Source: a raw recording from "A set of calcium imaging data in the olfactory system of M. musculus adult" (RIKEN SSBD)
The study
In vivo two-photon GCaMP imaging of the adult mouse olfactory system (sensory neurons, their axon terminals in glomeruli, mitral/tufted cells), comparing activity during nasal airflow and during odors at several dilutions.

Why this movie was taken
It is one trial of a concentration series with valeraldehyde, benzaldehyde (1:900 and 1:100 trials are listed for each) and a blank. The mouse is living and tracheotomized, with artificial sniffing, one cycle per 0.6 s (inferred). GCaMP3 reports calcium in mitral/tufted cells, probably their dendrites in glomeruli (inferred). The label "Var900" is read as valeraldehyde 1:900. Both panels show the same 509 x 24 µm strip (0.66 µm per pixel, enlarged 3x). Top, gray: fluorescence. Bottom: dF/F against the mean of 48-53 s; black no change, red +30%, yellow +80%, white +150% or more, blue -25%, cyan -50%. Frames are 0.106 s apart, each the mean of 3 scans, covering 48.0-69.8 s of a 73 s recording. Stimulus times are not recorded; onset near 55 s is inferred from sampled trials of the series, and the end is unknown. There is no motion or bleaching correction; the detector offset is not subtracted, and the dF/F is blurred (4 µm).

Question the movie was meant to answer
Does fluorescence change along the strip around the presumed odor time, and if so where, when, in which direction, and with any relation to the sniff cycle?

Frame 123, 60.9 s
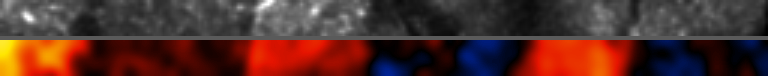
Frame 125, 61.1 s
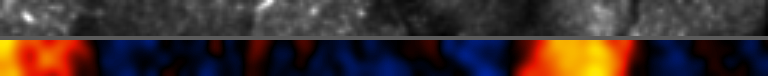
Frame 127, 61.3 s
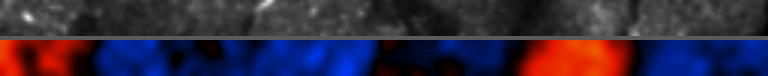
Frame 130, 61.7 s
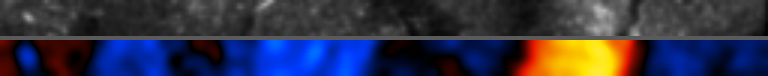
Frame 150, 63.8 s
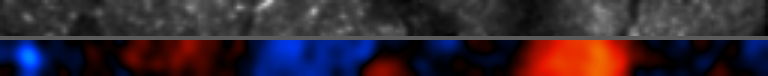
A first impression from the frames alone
One glomerular territory keeps pulsing for about 6 s after its neighbours shut off, at a shifted sniff phase. Seen: the small patch leads the central patch within each cycle during odor. At 61.7 s it climbs to about 73% while the central and compact-spot patches have collapsed. It then pulses every 0.6 s with shrinking height until about 67.6 s, with highs after the central highs once these return. Established: sensory axons sharing a receptor converge on a glomerulus, so a high-affinity receptor could report trace odor. Inference: exhaled or line-trapped odor may reach the epithelium on the other airflow phase, so the excitation could be flow-reversed. Alternatives are a latency shift at low concentration or a circuit change after inhibition. A low-concentration latency shift should grow as the odor clears, yet the notes describe a jump at about 61.6 s followed by a constant phase.

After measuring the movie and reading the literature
After odor ends, one bulb patch pulses half-cycle off
When the presumed odor stopped, one patch of a mouse's smell centre kept pulsing with each artificial sniff for about six more seconds, almost half a sniff cycle away from where it pulsed before odor; the patch did this in 4 of 4 odor trials (briefly in one) and not in the single blank, and the cause is untested.

What cannot be tested comes first. No airflow or odor trace exists, so the cause of what follows is inferred, and everything comes from one mouse with one trial per condition.

Mitral and tufted cell dendrites in this strip pulse with every artificial sniff even without odor. That pulsing serves as a clock: in the blank it keeps a 0.599 s period with 0.01-0.02 cycle scatter for 22 s. Against it the first reader's observation holds. In the 1:900 valeraldehyde trial the small patch leads the central patch during odor (-0.36 against -0.10 cycle). Around 61.2 s, as the left and central patches collapse, it moves within about one sniff to +0.33 and pulses with falling height until about 68 s. A one-cycle transition fits far better than drift or no change (residuals 0.32, 1.46, 1.85). The returning central pulse is near its pre-odor phase, so the pump did not slip.

The small patch's post-offset pulsing lies 0.42-0.48 cycle from its pre-odor phase in 4 of 4 odor trials; the left patch's lies about 0.5 away in 2 of 4, both 1:100. Over all adequately fitted territory-trials, 10 of 16 flip, 5 keep their phase and 1 is borderline; in the blank 0 of 5 flip. Averaging, blur and gamma cannot flip some patches and spare others in the same frames. The small patch's tail lasts about 2.5 s (benzaldehyde 1:900), 6.5 s (valeraldehyde 1:900), and beyond the recording at 1:100.

The leading explanation, at about 40%, is that odor retained in the airway or sniff tubing returns on the reverse stroke once incoming air is clean. A latency shift at low residual concentration is disfavoured: the pulse fades about eightfold while phase moves about 0.07 cycle. Circuit inversion is close behind, at about 32%.

Several measurements go against back-flow. Four of the ten flips are in patches at or below baseline, where rhythmic inhibition could invert phase. In valeraldehyde 1:100 the small patch is already near the flipped phase during odor, and the left patch restarts only after a pause. In valeraldehyde 1:900 the change from odor to post-odor is 0.3, not 0.5, and the central patch, excited during odor, does not flip. The blank is not silent either: its left patch responds during the odor window. If the odor comes from rig dead volume, the input is a feature of the apparatus.

The record says nothing on this; the probable source paper could not be read. The nearest paper opened, PMC13066794, shows lasting post-odor activity in mouse glomeruli; PMC3626767 suggests exhalation timing could mark retronasal odor. What is left as new is the near half-cycle flip at odor offset. Recording naris odor and pump phase, or using one-way flow, would decide.

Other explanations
Rival 1, circuit switch at offset (rebound, or rhythmic inhibition inverting phase), about 32%. For: 4 of 10 flips occur at or below baseline; many territories undershoot at offset; L in Val100 restarts after a pause. Against: the clearest rebound (d2 in Bz900, mean +49%) runs within 0.07 cycle of its pre-odor phase, and flipped S is well above baseline. Not testable here: no drug or inhibition control.

Rival 2, longer latency at low residual concentration with ordinary inhalation, about 12%. For: Val900 tail drifts slightly later (+0.010 cycle/s) as it fades. Against: the shift is complete in about one cycle; amplitude then falls about eightfold with about 0.07 cycle change; 1:900 and 1:100 tails have nearly the same phase.

Rival 3, relief of receptor-neuron adaptation or block as concentration drops, with slow off-kinetics, about 12%. For: S and L rise after offset in Val100. Against: explains height, not by itself the half-cycle phase.

Rival 4, pump, motion or display artefact, about 4%. Against: unflipped patches in the same frames in 3 of 4 odor trials, 0 of 5 flips in the blank, clock continuity. In Val100 no strong unflipped patch excludes a clock jump.

Rival 5, high-affinity glomerulus tracking trace odor: compatible with the above; would explain why S lasts longest, does not set phase.

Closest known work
Nearest opened: PMC13066794 (passages read): mouse mitral/tufted glomerular OFF responses persist after odor and are anticorrelated with ON. Same: lasting post-odor activity, suppression of previously excited glomeruli. Differs: no sniff-phase result in the passages read, and S here stays excited. Left as new: the near half-cycle phase flip at offset, patch by patch.

PMC12506969 (passages read): summarises Iwata 2017 as airflow-driven mitral/tufted oscillations with stable phase across flow rates and odor-induced phase shifts. Same: phase shifts under odor. Differs: no post-offset flip in the passages read.

PMC3626767 (passages read): glomerular input from retronasal flow is weaker and sparser; the authors say retronasal signals might be identifiable by exhalation phase. Same: the idea. Differs: slow indicator, steady flow, deliberate delivery.

PMC9008203 (passages read): review assigning orthonasal input to inhalation and retronasal to exhalation. Differs: conceptual.

PMC3027679 (passages read): rat bulb under imposed nasal airflow; nothing on offset in the passages.

PMC6397952 (not opened; abstract opening seen): mitral/tufted cells signalling concentration decrements; no phase flip in the text seen.

Patterson et al. 2013 'odor afterimage': seen only as a citation, not opened; title search did not return it.

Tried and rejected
A first sniff frequency (0.1782 cycles/frame) made phases drift even in the blank; replaced by the blank's phase slope. A check failed on a coding error. Rejected on data: steady drift, constant phase, pump jump (except Val100, where no strong unflipped patch exists), edge bleed. Narrowed after the count in a check: 'all active patches flip' is wrong (10 of 16). The blank is not silent: L rises by up to about 50% at 55-61.5 s, so it may carry a weak stimulus or valve effect; its phase does not change. Not testable: true airflow phase, odor at the naris, repeat variability, other animals. Ten literature searches found no post-offset half-cycle flip.

